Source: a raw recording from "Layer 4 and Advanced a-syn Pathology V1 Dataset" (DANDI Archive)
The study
Alpha-synuclein preformed fibrils, which seed Lewy-like aggregates, were injected into mouse primary visual cortex (V1), and neuronal calcium was imaged there in living mice months later. One set covers layer 4 at 3-6 months; this recording belongs to the advanced-stage set in Thy1-jRGECO1a mice.

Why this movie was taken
It is one of many recordings collected to follow V1 activity, here a spontaneous run 11 months after injection. The file does not say whether this mouse got fibrils or was a control. Two-photon imaging of jRGECO1a, a red calcium indicator in excitatory neurons that brightens when they fire; it does not label aggregates. Left: fluorescence, fixed contrast. Right: the same field as rise above each pixel's 30th percentile in this clip, black 0% to white +46%; fine speckle is noise and embossed edges are tissue motion. The clip is a 59.6 s excerpt (raw frames 2041-2640 of 3000, 10 Hz), four raw frames averaged per frame (0.4 s), rigidly aligned and smoothed in time and space, so brief events are blurred. Scale and depth are not given; the picture may be rotated or mirrored.

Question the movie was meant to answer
Which neurons, if any, change in fluorescence during this spontaneous run, when, where, and singly or together?

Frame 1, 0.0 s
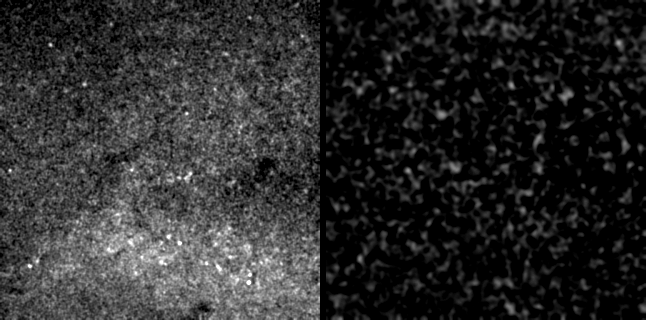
The tissue is primary visual cortex in a living mouse, where excitatory neurons expressing jRGECO1a sit in a felt of their own dendrites and axons. When such a neuron fires, voltage-gated channels let calcium in; calcium binds the indicator, which brightens within tens of milliseconds and fades over several hundred as calcium is pumped out. Without a controlled stimulus, V1 still fires, driven by recurrent circuits, thalamic input and arousal, sometimes in sparse single cells and sometimes in shared bouts. In other work, alpha-synuclein aggregates disturb synapses and excitability; this clip asks how neurons behave at 11 months, although this mouse's treatment is unknown and aggregates are unlabelled.

At the start the network looks quiet. The rise map holds only scattered weak patches at the level of noise, and even the brightest in the close-up lack a convincing cell body outline, so I would not call any neuron active yet. Resting fluorescence comes mostly from diffuse neuropil, stronger in one broad zone, with few resolvable somata. The dark gaps are probably blood vessels, which carry no indicator. The small bright puncta are much smaller than somata and show no matching rise; they are probably lysosomal indicator deposits or age-related lipofuscin, rather than firing cells.

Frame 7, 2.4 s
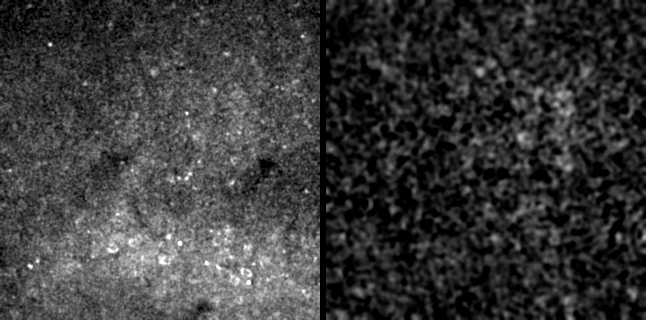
The network is leaving its quiet state and entering what looks like a shared bout of activity. Nothing rises above flicker until about 1.6 s. Calcium then climbs over two successive frames across much of the field, most strongly in the dimmer neuropil beyond the large vessel gap from the bright zone. The rise is mostly diffuse, as expected if many fine dendrites and axons load calcium together, probably from common synaptic drive or a change in arousal. A few compact, roughly soma-sized spots stand out within it by 2.4 s and may be cell bodies joining in, but none is yet distinct enough to call a lone firing neuron. Fine structure across the field keeps the same sharpness as the signal rises, so a focal shift is an unlikely cause.

Several somata in the bright zone now appear as rings, with indicator in the cytoplasm around a darker nucleus. They show little local rise, so clearer outlines alone do not mean they fired.

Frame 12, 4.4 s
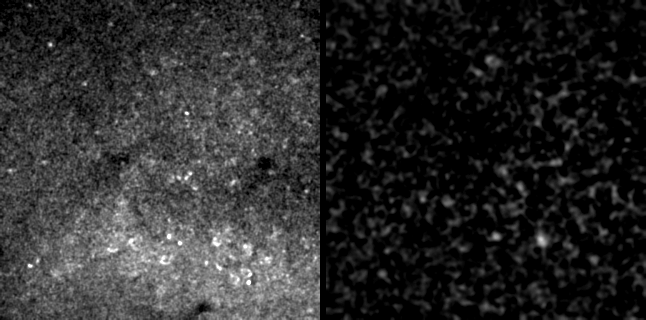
Individual neurons now emerge from the shared activity, firing in a loose succession rather than together. A soma in the dim neuropil, one of the faint spots at 2.4 s, brightens by about 60-70% at 2.8-3.2 s, then is nearly back to baseline by 4.0 s. This fits a short burst of spikes; the indicator half-decays in 0.11-0.18 s in V1 of Thy1-jRGECO1a mice (PMC6181368), so frame averaging sets much of the visible length. As it fades, a compact body in the bright zone rises from 3.2 s, peaks around 3.6-4.0 s and wanes. A spot near a vessel gap flares more weakly at 3.6 s, and a ring-shaped soma in the bright zone brightens at 4.4 s.

The diffuse rise weakens over the same interval and has subsided by 4.4 s, so population drive is probably waning while a few cells still fire. Staggered peaks argue against one focal shift causing these local signals, but do not show that one cell drives the next. The compact body coincides with a persistent bright spot, so at least this one is an excitable cell rather than an inert deposit.

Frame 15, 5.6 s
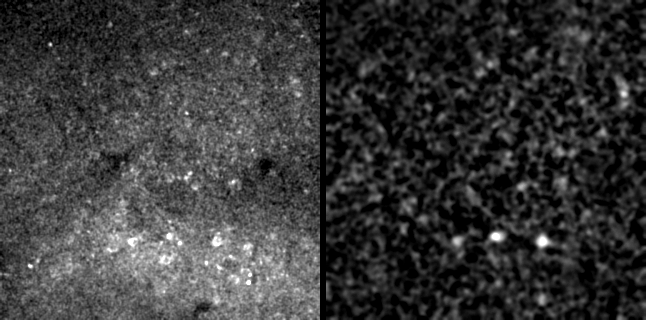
A few neurons in the bright zone are now active for longer or repeatedly, and three of them overlap. The ring-shaped soma that began at 4.4 s brightens further by 4.8 s and stays high through 5.6 s. Calcium held up for over a second suggests continued spiking, since after a single brief burst this indicator should half-decay in under 0.2 s (PMC6181368). The compact body that peaked around 3.6-4.0 s falls almost to background by 4.8 s, then climbs through 5.2 s to a stronger second transient at 5.6 s. This repeat strengthens the case that it is an active neuron.

At 5.6 s a second ring-shaped soma in the same zone rises more weakly, as does a spot in the dimmer neuropil near the field edge. The neuropil lifts diffusely after 4.4 s and by 5.6 s is nearly as high as at 2.4 s, so shared drive has probably returned. Many nearby somata stay flat, which argues against a focal shift and suggests selective recruitment, though common input and local connections cannot be separated here.

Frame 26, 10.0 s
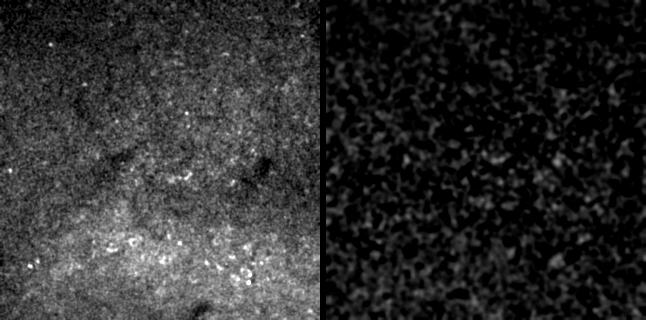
The network holds a raised, shared state for about four seconds and then runs down, with individual cells dropping out at different times. In the bright zone, the first ring-shaped soma peaks around 6.0 s at nearly half above its resting level and is weak by 7.2 s. The weaker second ring also fades by then. The compact body dims at 6.4-6.8 s, stands out alone at 7.2-7.6 s and has mostly faded by 8.0 s. Their different time courses suggest separate spike trains within a shared active period.

Diffuse calcium does not move as one. At 7.6 s it is raised about 8% in the dim neuropil but only about 1% in the bright zone, suggesting input to one region. Several faint spots appear there; one strengthens by 8.4 s, when another appears between the vessel gaps. At 8.8 s both regions rise together, at least as strongly as at 2.4 s, and the first ring fires again.

By 10.0 s local transients are gone and the neuropil has fallen, though not below its opening level, consistent with waning drive. The compact body is back near its resting brightness, so its earlier signal was largely activity.

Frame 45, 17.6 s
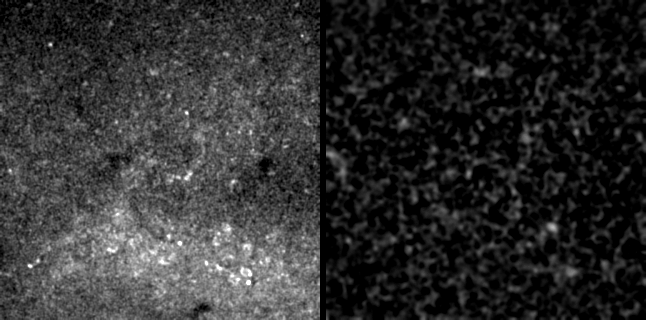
The network first falls to its lowest level so far, then returns to a partly shared episode in which some neurons fire again. At 12.0-12.4 s, with neuropil at its minimum, one soma in the bright zone rises almost alone, so its spiking probably needed no broad population drive. At 12.8-13.6 s several separate cells follow within about a second: the dim-region soma that fired at 2.8-3.2 s, a source touching the first ring in the bright zone, and compact spots toward one field edge. The dim neuropil lifts with them far more than the bright zone, so drive to that region probably helped recruit them. A cell beyond the vessel gap then stays active through 14.0-14.8 s, reaching about 60% above rest.

A source at the field edge fires at 15.6-16.0 s. At 16.4 s, within a second diffuse lift, the compact body of the bright zone is active again with a spot at a vessel gap's margin, where movement could contribute. By 17.6 s both are lost and another bright-zone soma is active, with a weaker rise near a neighbouring ring. The turnover is therefore partial, mixing new cells with returning ones.

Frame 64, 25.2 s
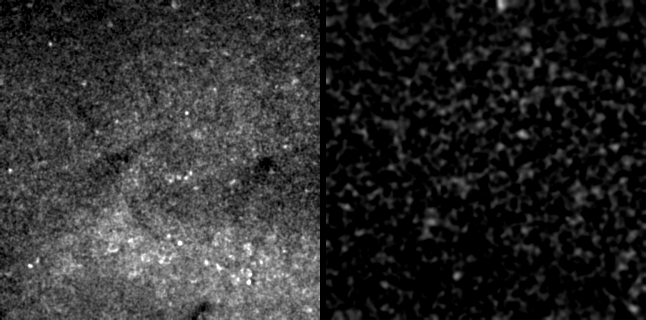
Activity moves between the two neuropil regions, and some neurons fire more than once. After a near-quiet moment at 18.8 s, when only a spot in the dim neuropil and the earlier ring's faint signal stand out, two somata in the bright zone are strongly active at 20.0 s. The compact body of that zone, already known to fire, rises with them and peaks last, around 20.8 s. They probably share an input, though coincidence is possible, and the diffuse lift at this moment is mainly in the bright zone.

At 21.6 s those signals are gone and the dim neuropil rises diffusely, with several compact spots in it, resembling the earlier shared bouts. This is lost by 22.8 s, consistent with a short pulse of synaptic drive. One of the strong 20.0 s somata is active again at 22.8-23.2 s. At 23.6-24.0 s two other bright-zone cells fire strongly while its former partner rises only weakly. Their separate returns argue against a fixed ensemble.

A dim-region cell that took part at 21.6 s fires again at 24.8 s. By 25.2 s only weak spots remain, plus a signal at the field edge at the site that fired at 15.6-16.0 s, so a cell there is more likely than movement alone.

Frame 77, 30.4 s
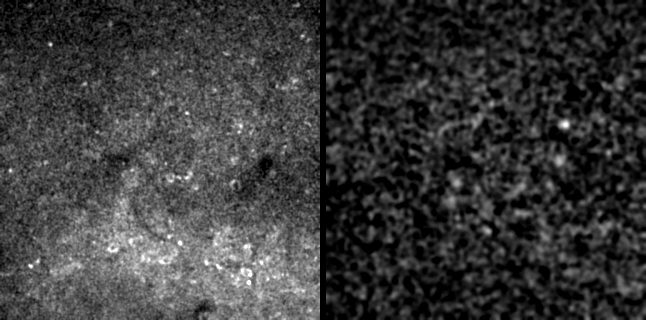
The network passes through brief, sparse firing and then returns to a broad rise. No local transient stands out at 26.0 s. At 26.8 s, two adjacent spots in the dim neuropil rise together while the bright zone is very low; they may be two small cells or parts of one. They are gone by 28.0 s, when a bright-zone soma fills in with calcium and a compact spot near the far field edge flares. By 28.8 s activity has moved to a ring-shaped neighbour, and at 29.6 s one of the two somata paired at 20.0 s rises weakly. This turnover again favours separate, short spike trains.

Neuropil lifts diffusely from 28.8 s, first mainly in the bright zone at 29.2 s and then in both regions by 30.4 s, when it is as strong as at 2.4 s. One compact spot near the earlier pair, at or beside a site active at 8.4 s, then fires strongly above weaker patches. Shared drive has probably returned. A curved line along a vessel edge marks slight tissue movement, which could add to the patches near the vessel, but fine structure elsewhere stays equally sharp.

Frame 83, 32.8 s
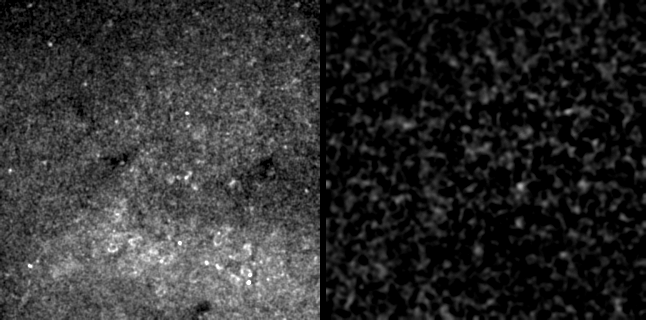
Two neurons between the vessel gaps now fire strongly in overlapping bouts, while most cells around them stay flat. The compact spot in the dim neuropil is still active at 30.8 s and fading by 31.2 s, as a soma at the edge of the small central cell cluster loads with calcium. It climbs steeply to about 80% above rest at 31.6-32.0 s, shrinks at 32.4 s and is close to baseline by 32.8 s. Calcium held this long suggests a train of several spikes, followed by clearance. A second cell nearer a vessel gap joins at 31.6 s, peaks around 32.0 s and fades sooner. They probably share an input, but one overlap cannot show a connection.

These cells fire within a broad bout: the diffuse lift persists from about 29 s and at 32.0 s matches the level at 2.4 and 30.4 s in both regions, before dropping sharply by 32.8 s. Few other somata join, so population drive need not recruit many cells strongly. An elongated weak patch in the dim neuropil could be a dendrite or movement.

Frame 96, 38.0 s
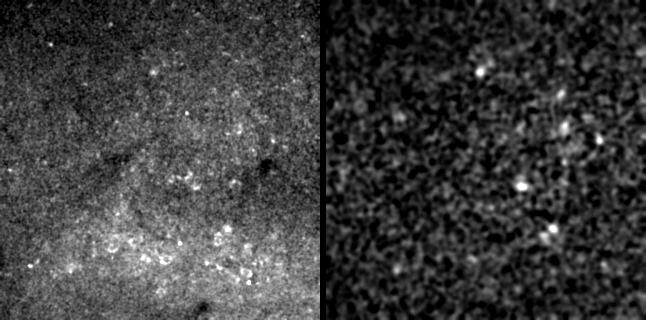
V1 shifts from sparse, staggered firing to its clearest joint recruitment of distinct neurons so far. At 33.6 s, neuropil calcium lifts on one side of the field, with compact spots in the dim neuropil and at the bright zone's edge, then subsides. A dim-region cell fires at 34.0-34.4 s, and two more fire strongly together at 35.2-36.0 s, one of them near the far field edge where a spot rose at 5.6 s. At 36.4 s one of the bright-zone somata paired at 20.0 s is active almost alone. The field is near-quiet at 37.2 s.

From 37.6 s, and most clearly at 38.0 s, about seven compact sources are bright together: several in the dim neuropil, including the soma that fired at 2.8-3.2 s, two neighbours in the bright zone, and the central cluster's edge soma from around 32 s. Neuropil rises broadly with them, so a shared input or arousal change probably recruited them, though recurrent excitation or some coincidence could contribute. Many visible rings stay flat, favouring selective spiking. Their decay is not yet visible.

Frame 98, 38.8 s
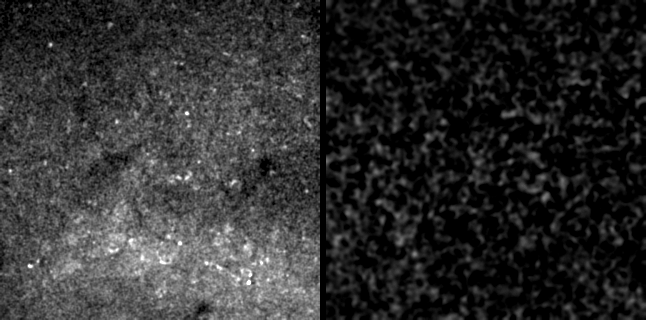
The joint bout ends within about 0.8 s, as the recruited neurons fall quiet nearly together. By 38.4 s, calcium has dropped in all the compact sources. Those nearer the far field edge are close to background, while the central cluster's edge soma, the recurrent dim-region soma and the bright-zone pair keep weaker signals. This graded fall fits brief spike bursts followed by calcium clearance, with the lingering cells probably having fired more or later. A ring-shaped soma near the vessel gap rises weakly at 38.4 s, perhaps a late recruit.

By 38.8 s no local transient remains and the neuropil has fallen to an ordinary low level, though not as low as in the quietest moments such as 12.0 s, so shared drive has probably waned rather than stopped. Fine structure across the field is as sharp as during the bout, so a focal shift is an unlikely explanation for the drop. Frame averaging still blurs the fall, so it cannot be used to time calcium clearance or prove complete silence.

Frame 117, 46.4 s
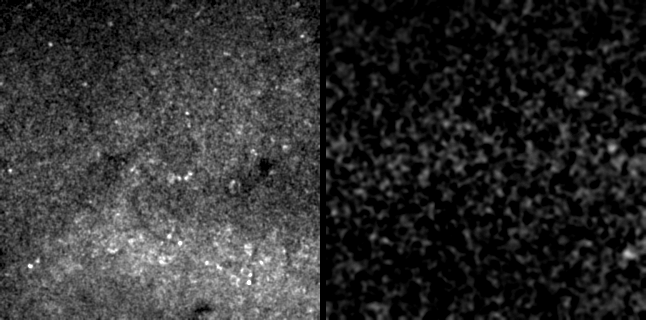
V1 returns to short, selective episodes, with the dim neuropil supplying most of them. At 40.0 s, neuropil calcium lifts broadly there, far more than in the bright zone, with two compact spots at sites that have fired before. One stays active at 40.4 s, and the lift is gone by 41.2 s. This resembles the earlier shared bouts and probably reflects a brief pulse of drive to that region. At 41.2 s activity is down to one bright-zone soma, the cell active at 36.4 s, which also brightens in raw fluorescence. A faint diffuse patch returns to the dim neuropil at 42.4 s while the bright zone is very low.

At 44.0 s, two well-separated cells there fire strongly, with weaker spots near the field edge and a vessel gap. One is the soma that fired at 2.8-3.2 and 38.0 s; it remains active through 44.8 s while its partner fades, and a moderate neuropil lift follows them. They may share an input, though coincidence is possible. All are near background by 45.2 s, fitting short bursts followed by clearance. By 46.4 s a different spot at the bright zone's edge is active, with weaker ones near the vessel.

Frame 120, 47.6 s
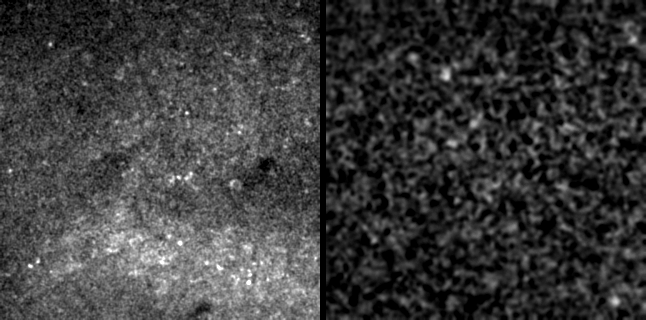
V1 hands activity from one small set of cells to another within about a second, while a strong diffuse rise builds around them. The bright-zone edge cell remains active at 46.8 s as a cell in the dim neuropil fires, at the site active at 40.0-40.4 s, and the spots near the vessel strengthen. That cell stays high through 47.2 s, while the edge cell and vessel spots fade, and is lost in the background by 47.6 s. This fits a short spike burst followed by calcium clearance. The faint diffuse patch beside it may be its dendrite or neighbouring neuropil.

Farther off, a short row of weak spots in the dim neuropil shifts its strongest point from one end to the other by 47.6 s, probably adjacent cells or one process. A new spot is then active at the bright zone's far edge.

Neuropil climbs about 5% across the whole field by 47.2-47.6 s, somewhat more than at 2.4 s, with few distinct cells firing together. Common drive is therefore probably substantial, but much of its calcium may lie in fine dendrites and axons rather than in strongly spiking somata of this plane.

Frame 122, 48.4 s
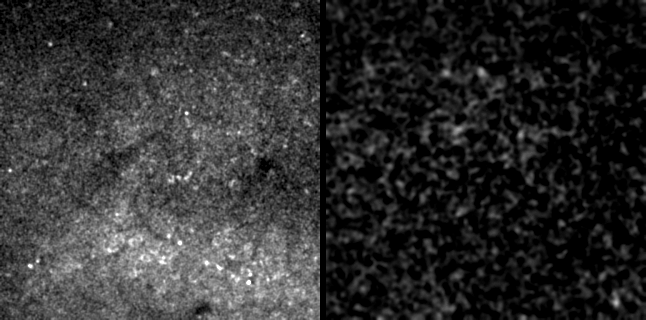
V1 runs down again as two small sources pass their peaks and diffuse calcium signal falls. The cell at the bright zone's far edge strengthens to a peak at 48.0 s and has weakened by 48.4 s, fitting a short spike burst followed by calcium clearance. The strongest spot of the row in the dim neuropil holds through 48.0 s and then weakens as a neighbouring compact body rises. That neighbour lies exactly where the dim-region soma fired at 2.8-3.2, 38.0 and 44.0-44.8 s, so it is probably the same neuron beginning another transient. The two are distinct places, so this is not one cell fading and returning.

Neuropil falls most on the vessel-gap side and least in the dim neuropil around these spots, suggesting that shared drive is waning unevenly. Individual ring outlines vary at this time, but fine structure across the field stays equally sharp, so the drop is more likely a fall in activity than a change of focus.

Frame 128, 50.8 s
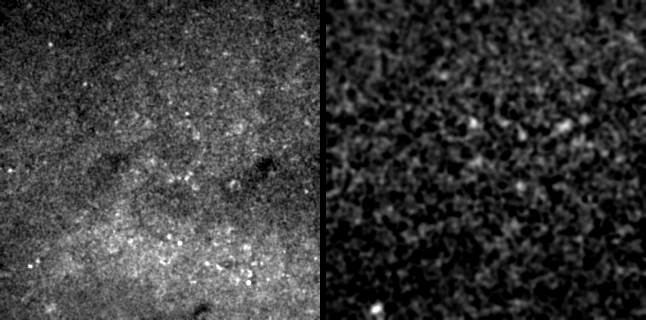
One neuron now fires almost alone, and a strong, regional rise follows. The dim-region soma that began to rise at 48.4 s brightens strongly at 48.8-49.2 s while neuropil stays low, then decays through 50.0 s and is lost by 50.4 s. This fits a short spike train followed by calcium clearance, and shows that the cell, which also fired in the joint bout at 38.0 s, can fire without broad recruitment.

As it fades, two neighbouring sources in the dim neuropil toward a vessel gap rise at 49.6 s. One weakens by 50.0 s while the other, at a site already active at 46.8 s, stays active through 50.4 s, so they are probably separate cells. Diffuse calcium signal then climbs across the dim neuropil with several weaker spots. At 50.4 s that region is up about 5% while the bright zone has not moved, in absolute signal as well as in fractional change, which points to regional drive. At 50.8 s a compact source flares at the field edge beyond the bright zone, where a weaker signal appeared at 28.4 s, so it is probably an isolated firing cell.

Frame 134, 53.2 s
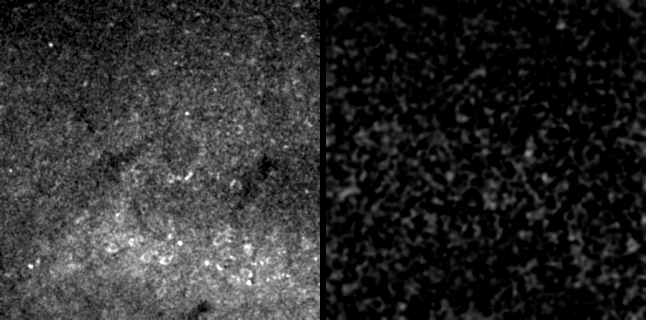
The regional bout spreads briefly and then gives way to single-cell firing and near-quiet. At 51.2 s the diffuse lift reaches the bright zone too, making this one of the strongest field-wide rises so far, while the isolated field-edge cell is still strongly active. That cell is lost by 51.6 s, fitting a short spike burst followed by calcium clearance.

Activity then passes between neighbours beside a vessel gap: one spot is active at 51.2-51.6 s as a second appears, peaks at 52.0 s and is gone by 52.4 s. Farther into the dim neuropil, the soma that fired alone at 48.8-49.2 s starts again at 52.0 s, peaks at 52.4 s, fades at 52.8 s and is lost by 53.2 s, only about three seconds after its previous transient. A cell toward the field edge that joined the 38.0 s bout is briefly active with it at 52.4 s. Neuropil shows no new bout around them, so broad drive was probably not needed.

By 53.2 s shared drive has probably waned. Fine structure across the field is no sharper or softer than before, so this quiet is unlikely to be a focal effect.

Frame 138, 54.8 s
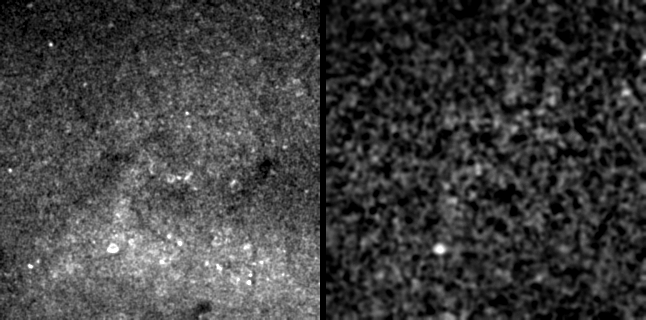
V1 leaves its near-quiet state, first through single-cell firing and then through the strongest field-wide rise so far, with one strongly active neuron. A bright-zone soma, the one that fired almost alone at 12.0-12.4 s, brightens modestly at 53.6-54.0 s and is lost by 54.4 s, fitting a short spike burst. A small source between the vessel gaps appears at 54.0 s and is gone just as quickly.

At 54.4 s a different bright-zone neuron starts to load with calcium, and by 54.8 s it is the strongest source in the field. Its ring was already visible at 53.2 s without any rise, so this brightening probably reflects a spike train rather than a cell coming into focus. Neuropil climbs over the same two frames by about 7% in both the bright zone and the dim region, with compact spots near the field edge. A rise this synchronous and widespread suggests strong common drive or a change in arousal, yet most ring-shaped somata in this plane stay flat, so the drive recruits few of them strongly.

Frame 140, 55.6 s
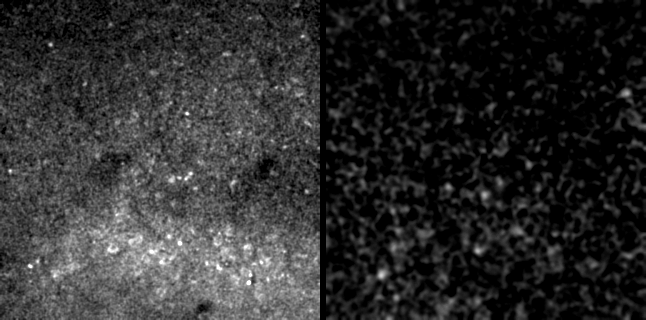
The strong shared bout winds down, first in the dim region and then in the bright zone, as activity passes to different cells. The strongly active bright-zone neuron has lost most of its rise by 55.2 s and is near background by 55.6 s, though its soma is still outlined. This supports a short spike train followed by calcium clearance. As it falls, a second soma near the end of the bright zone fires at 55.2 s, also brightening in raw fluorescence, and still holds a weaker signal at 55.6 s. A source near the far field edge of the dim neuropil, already raised at 54.8 s and active in the same place at 35.2-36.0 s, follows a similar course.

Diffuse calcium has halved in the dim region by 55.2 s while the bright zone is still fully raised, so the two regions probably lose their drive at different times. By 55.6 s both have fallen sharply, and only faint new spots appear, including one near the central cluster and one at a bright-zone ring; both are too weak to call firing with confidence.

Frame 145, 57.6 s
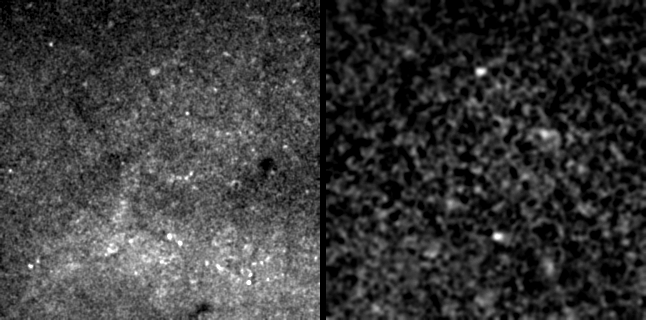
V1 first settles into near-quiet, then enters another broad rise in which three separate sources fire. The signals left at 55.6 s are mostly lost by 56.0 s, consistent with calcium clearance, and neuropil stays low through 56.8 s. Only two small bright-zone spots and a faint patch near the field-edge vessel stand out then, and vessel movement could explain the patch.

At 57.2 s a source in the dim neuropil brightens, at or beside one of the pair seen at 26.8 s, and by 57.6 s its signal has spread into a wider patch, perhaps from adjoining dendrites or a neighbouring cell. The compact body of the bright zone, faint at 57.2 s, is strongly active at 57.6 s, as is the soma far into the dim neuropil. Both have fired repeatedly, so fresh spiking is more likely than refocusing.

The staggered starts within a diffuse lift of about 5%, similar in both regions, suggest shared drive with selective spiking. One vessel gap fills in slightly, which scattered light from the brighter neuropil or small local movement could produce.

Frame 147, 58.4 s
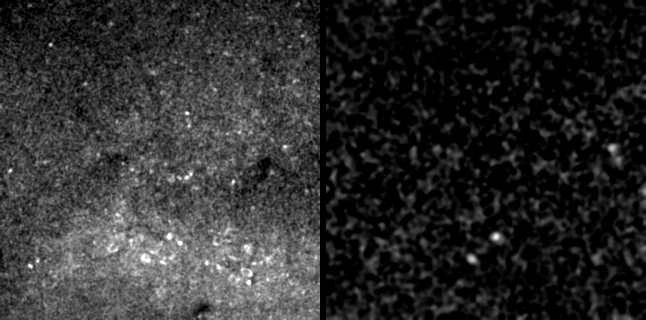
The shared bout collapses, leaving one bright-zone neuron firing on and a neighbour joining it late. The patch by the vessel gap is lost by 58.0 s, and the recurrent soma far in the dim neuropil weakens then and is gone by 58.4 s, fitting short spike bursts followed by calcium clearance. The compact bright-zone body instead stays strong through 58.0 s and is only moderately lower at 58.4 s, so it probably fired a longer spike train.

At 58.4 s a nearby soma rises and brightens in raw fluorescence. The same two cells also overlapped at 20.0 s, but each has fired without the other since, so any shared input is intermittent. A weaker source near the field edge lies at a persistent punctum, but its rise is wider than the punctum and the same place was active at 13.2 and 46.8 s, so a cell or process there is more likely than movement alone.

Neuropil drops sharply between 58.0 and 58.4 s, in both regions, as shared drive probably wanes. Some ring outlines change, but fine structure across the field keeps its sharpness.

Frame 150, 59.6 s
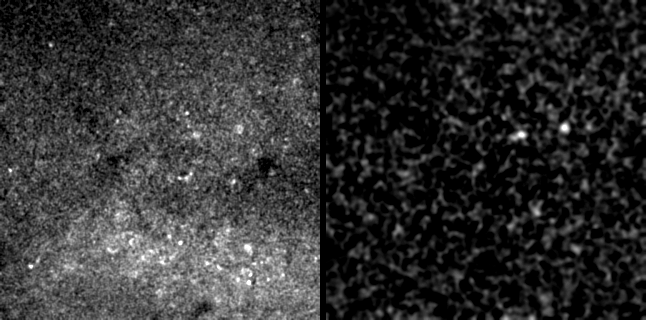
The clip ends in V1's selective mode, with firing passing from the bright zone to two neurons in the dim neuropil. The two bright-zone cells fade together by 58.8 s and are lost by 59.2 s, fitting calcium clearance after their spike bursts. The source near the field edge instead peaks at 58.8 s and is gone by 59.6 s.

One dim-region cell begins to load at 59.2 s and is strong by 59.6 s, when a second joins it nearby. Both brighten in raw fluorescence without a broad neuropil lift, and both sites were raised together at 40.0 s, so they probably fired, perhaps from a shared input. The coarser flecks in the last frame look like noise, not recruitment.

Over the minute, V1 alternated between sparse, staggered firing and brief shared bouts, with changing groups drawn partly from the same recurrent cells. Without known treatment or a control, this cannot be tied to alpha-synuclein pathology.

